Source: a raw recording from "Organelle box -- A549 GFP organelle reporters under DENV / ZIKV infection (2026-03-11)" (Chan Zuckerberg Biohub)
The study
Live A549 human lung adenocarcinoma cells, each well carrying one of six GFP-tagged organelle markers, were imaged in 3D on a spinning-disk confocal in two uninfected wells, a Dengue virus well and a Zika virus well. The collection allows organelle reporters to be compared across these conditions.

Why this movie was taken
It is one of 9 fields filmed with the EDC4 marker in Zika virus well D5; nobody chose it for what it shows. Two grey panels show the same field. Left: GFP-tagged EDC4, a P-body marker, as a maximum projection that may not span the cells' whole depth, shown with gamma 0.7 and fixed contrast; the brightest parts can saturate. Right: label-free phase reconstructed from brightfield, one plane. There are 4 frames, at 0, 6, 12 and 18 h after the first; filming began a few hours after virus was added, exact delay and dose not given. Scale 0.353 µm per pixel. No channel reports which cells are infected. Cells can move, divide or detach unseen between frames. Bleaching, drift and focus are not corrected. Fields of one well may overlap and are not independent replicates.

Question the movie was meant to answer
In a well given Zika virus, do the distribution and brightness of GFP-EDC4, and the shape and number of cells, change over 18 h, and if so how?

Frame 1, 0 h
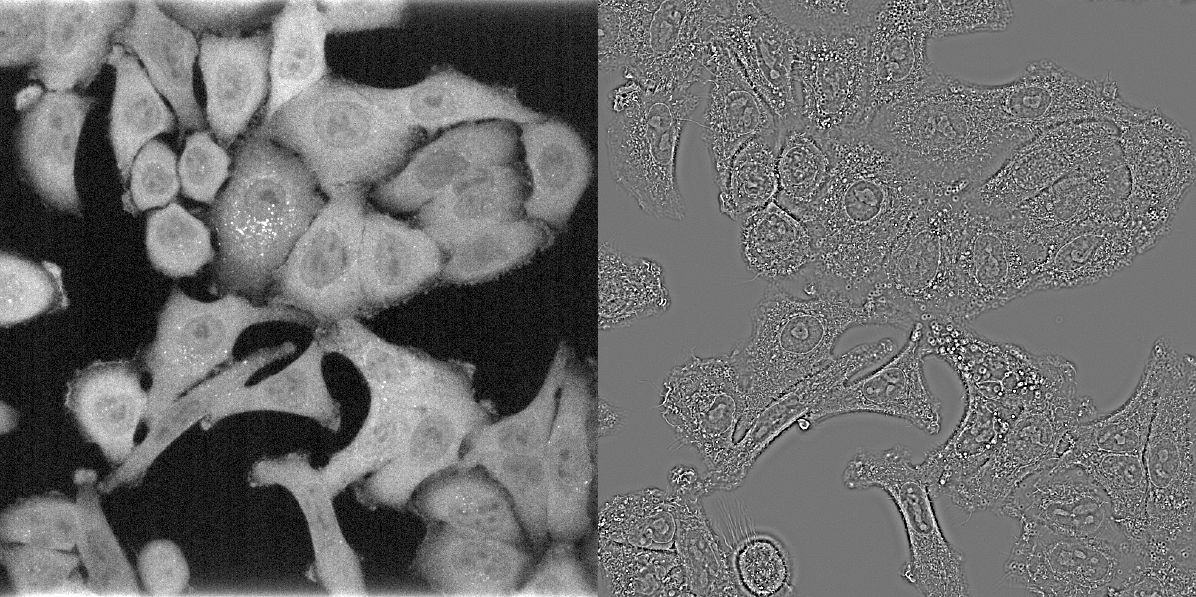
EDC4 is a scaffold of the mRNA decapping machinery. It brings DCP2 together with its activator DCP1a, and part of the pool condenses with untranslated mRNA into P-bodies while the rest stays dispersed in the cytosol. Zika virus bears on this system because its positive-strand RNA is translated and copied at ER membranes in the cytoplasm. In other flavivirus infections, a viral RNA fragment stalls the decay enzyme XRN1, and P-body components are lost or recruited to replication sites (PMC3939463). The movie asks whether EDC4 redistributes and whether the cells survive.

A few hours after virus was added, these A549 cells form spread, adherent islands with open gaps, and most look healthy. GFP-EDC4 is mainly diffuse in the cytoplasm and dimmer over nuclei, with small, sparse puncta, probably P-bodies. Cells differ: one large cell has a dense cluster of bright, uneven granules on one side of its nucleus, which could be P-bodies or tagged protein in other compartments. Phase shows small, round, refractile bodies crowding two adjoining cells in the lower island. They leave no holes in the EDC4 signal, so they are probably lipid droplets or lysosomes rather than fluid vacuoles. Near the bottom edge, a rounded cell tethered by retraction fibres is probably in mitosis, since EDC4 fills it evenly with no dimmer nucleus. Neither the granules nor the refractile bodies identify infection, so this frame serves as an early reference, not an uninfected baseline.

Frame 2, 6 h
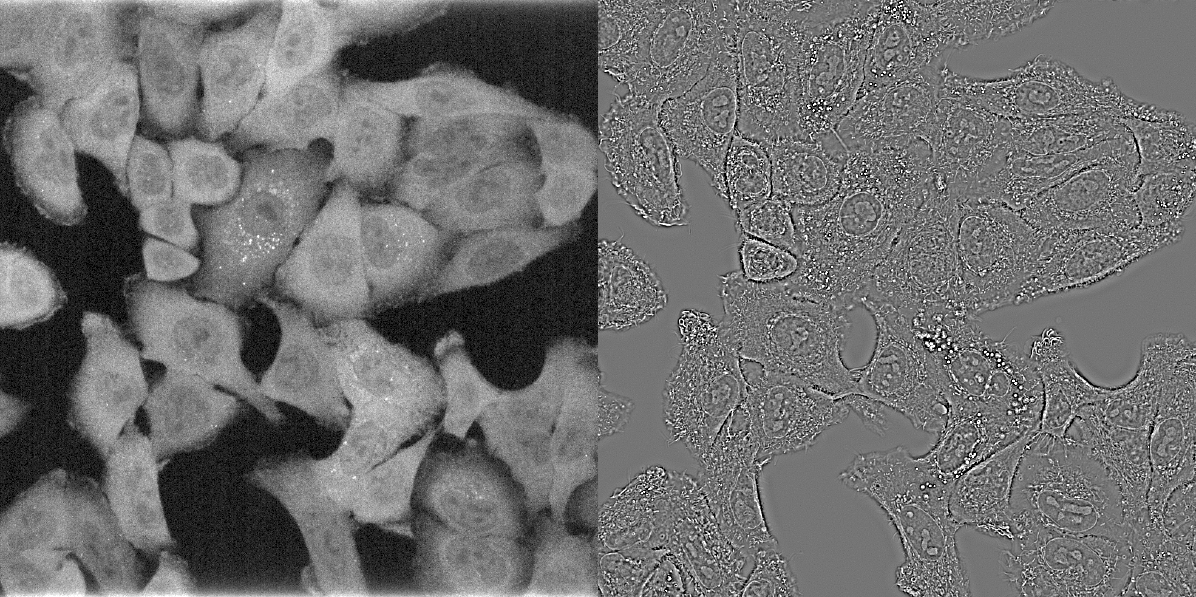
Over these 6 h the A549 population keeps moving and probably dividing, with no visible wave of death. The tethered round cell is gone, and two spread cells now lie at its place and just above it, where the gap had been; it most likely finished mitosis and both daughters flattened. Beside the granule-rich cell, one small cell has given way to a closely paired, smaller two, and the large cell on its other side also seems replaced by two. All fit division, though none was caught in progress. The elongated cells in the lower island have shortened or spread, opening and closing the gaps between them.

GFP-EDC4 stays mostly diffuse. The granule cluster keeps its place beside the same nucleus but is already thinning, from about 35 bright granules to about 20, a larger fall than the cell's roughly 12% dimming of diffuse EDC4. Elsewhere puncta shift both ways: a lower-island cell has lost most of its dots, while a neighbour of the granule-rich cell has gained some. That suggests cell-by-cell P-body turnover, or granules moving through the imaged depth, rather than concerted virus-driven loss. The cells rich in refractile bodies remain attached and well spread, with the bodies now mostly toward their margins.

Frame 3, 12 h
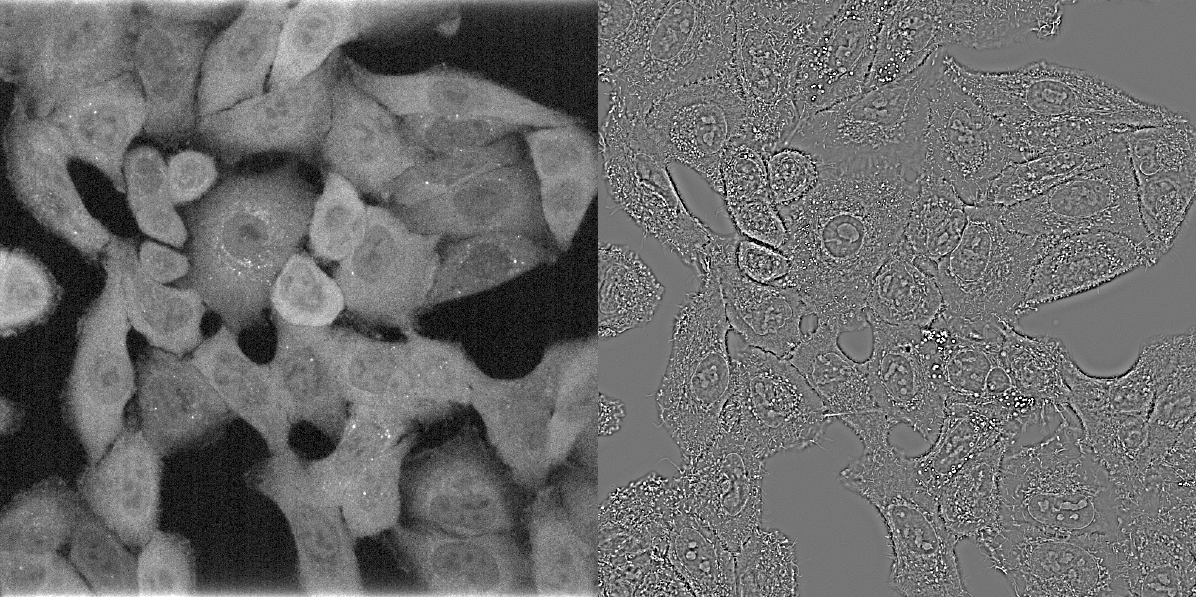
The granule-rich cell is losing EDC4 bodies rather than relocating them: only about 10 bright granules remain of roughly 20, still mostly on the original side of the nucleus and about as far from its centre as before, now in a sparser arc with faint ones on the other side. The cell has also spread into a rounder outline. Partial P-body dissolution could do this, though flattening or movement out of the imaged depth would look similar. Zika replicates on perinuclear ER, but a single cell with no infection marker cannot tie the change to virus.

Elsewhere, puncta still change cell by cell. The granule-rich cell's neighbour has lost most of its dots, while a cell at the edge of the next island and another in the lower island now hold bright ones, so there is no field-wide P-body loss. Two compact cells stand where one triangular neighbour was, probably daughters of an unseen division; their brighter diffuse EDC4 may simply reflect thicker cytoplasm. Migrating cells have joined islands across former gaps. The refractile bodies persist in the lower island, no cell yet has clear EDC4-free lumens, and there is no widespread detachment.

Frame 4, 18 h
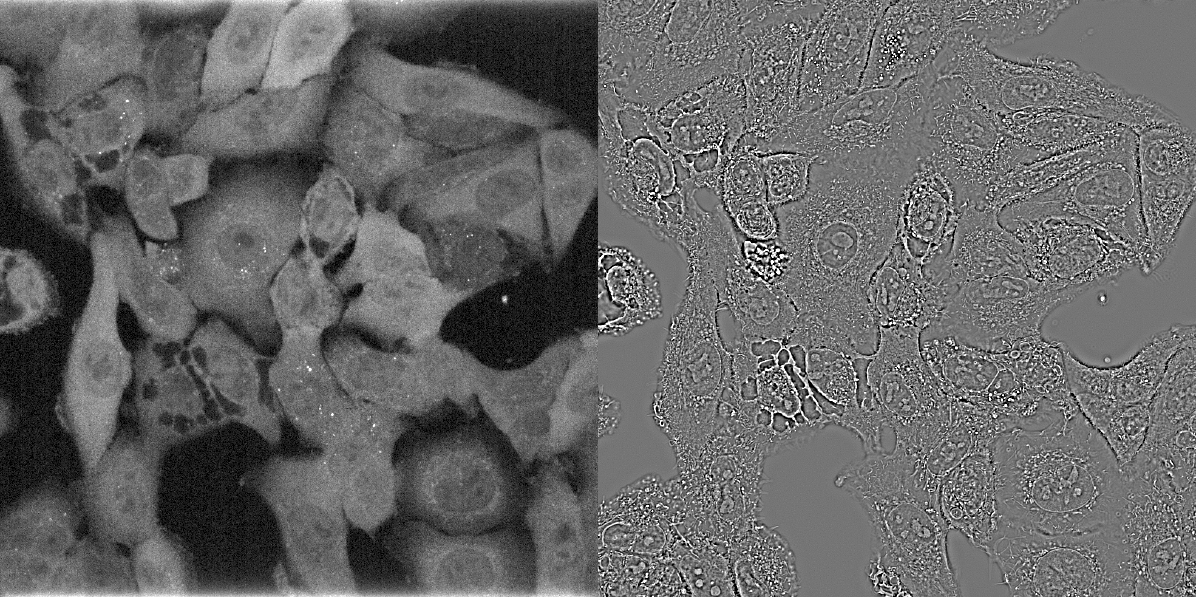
Several cells have now filled with large vacuoles, the clearest stress response so far. Two adjoining cells at the island margin, the isolated cell cut by the field edge, a pair below the granule-rich cell and a compact cell beside it hold smooth compartments that exclude GFP-EDC4 and have sharp phase borders, many around nuclei. Most lumens are far dimmer than cytosol yet brighter than open medium, so they lie within cells rather than being gaps between them. They arose within 6 h. In other Zika-infected human cells, swollen ER forms similar vacuoles before a paraptosis-like death (PMC6971992), and similar vacuoles appear by 18 h in two other fields of this well but not in two uninfected fields examined. Infection is therefore a strong candidate; swollen endosomes or macropinosomes remain possible.

A small neighbour of the granule-rich cell has turned into a mass of coarse, refractile globules and is probably dying. It has gained bright EDC4 dots it lacked at 12 h, while its diffuse EDC4 fell only slightly more than in the field as a whole. The granule-rich cell retains only a few bright granules, continuing its earlier loss. Yet a vacuolated cell at the island margin and several lower-island cells hold puncta, so vacuolation does not require P-body loss. Beyond the compact cells, one spread cell now appears as two, so division may continue alongside stress. Most cells remain attached.

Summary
EDC4 helps assemble the mRNA decapping machinery, exchanging between a dispersed cytoplasmic pool and P-bodies. Zika RNA is translated and copied in the same cytoplasm, at ER membranes. At 0 h, these A549 cells held mainly diffuse EDC4 with sparse puncta; one large cell had a dense granule cluster beside its nucleus. By 6 h, cells had moved and probably divided, a rounded mitotic-looking cell giving way to two spread ones, while puncta rose in some cells and fell in others. The cluster thinned steadily, from about 35 bright granules to 20, 10 and 7, without clearly relocating. Between 12 and 18 h, several cells filled with large vacuoles that exclude EDC4, and one small cell became coarsely globular and gained bright EDC4 dots, probably dying. Vacuolation is consistent with late viral stress on the ER, known from other Zika-infected human cells (PMC6971992), but neither infection nor the origin of the vacuoles is shown here. Most cells stayed attached.

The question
This movie answers partly. Cell shape clearly changes: EDC4-free vacuoles are absent at 12 h and prominent in a minority of cells at 18 h, in both panels. Similar vacuoles appear in two other fields of the Zika well but not in two uninfected fields or one Dengue field, which ties them to this well, though not to infected cells. EDC4 distribution changes cell by cell, without field-wide P-body loss. At 18 h, bright puncta were denser in all three Zika-well fields (about 19–26 per 10,000 µm², against 4–5 in the uninfected fields, where they had declined). Diffuse EDC4 fell by about 39% over 18 h, more than in the uninfected fields (15–20%) or the other Zika fields (20–24%). Bleaching probably explains part; cell thinning, focus or real protein loss could explain the rest. Cell cover rose from about 67% to 77%, with probable divisions and no mass detachment, but cells were not counted. One Zika well and a few fields cannot establish a virus effect.

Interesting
1. Vacuolation appears within one 6 h interval both in adjoining cells and in the isolated cell at the field edge. Cells infected by the inoculum could reach the same late stage together, while neighbours might share lineage or local spread. The timing here is clear, the cause uncertain. Faster imaging with ER and endosome markers, then viral envelope or dsRNA staining, would test this.

2. Some vacuolated cells keep EDC4 puncta, and the dying cell gained them, while the granule-rich cell loses most of its own without obvious vacuoles. P-body remodelling and vacuolation may therefore be separable, and stressed cells may retain or build P-bodies. I am moderately confident of the first, since puncta can leave the imaged depth. Full-depth tracking with DDX6 or DCP1a and viral RNA FISH would help.

3. Of two compact cells beside the granule-rich cell, probably sisters at 12 h, one is clearly vacuolated by 18 h and the other is not. If they are sisters, division may share out infection or stress unequally. This is speculative from one pair; lineage tracking with an infection reporter could test it.

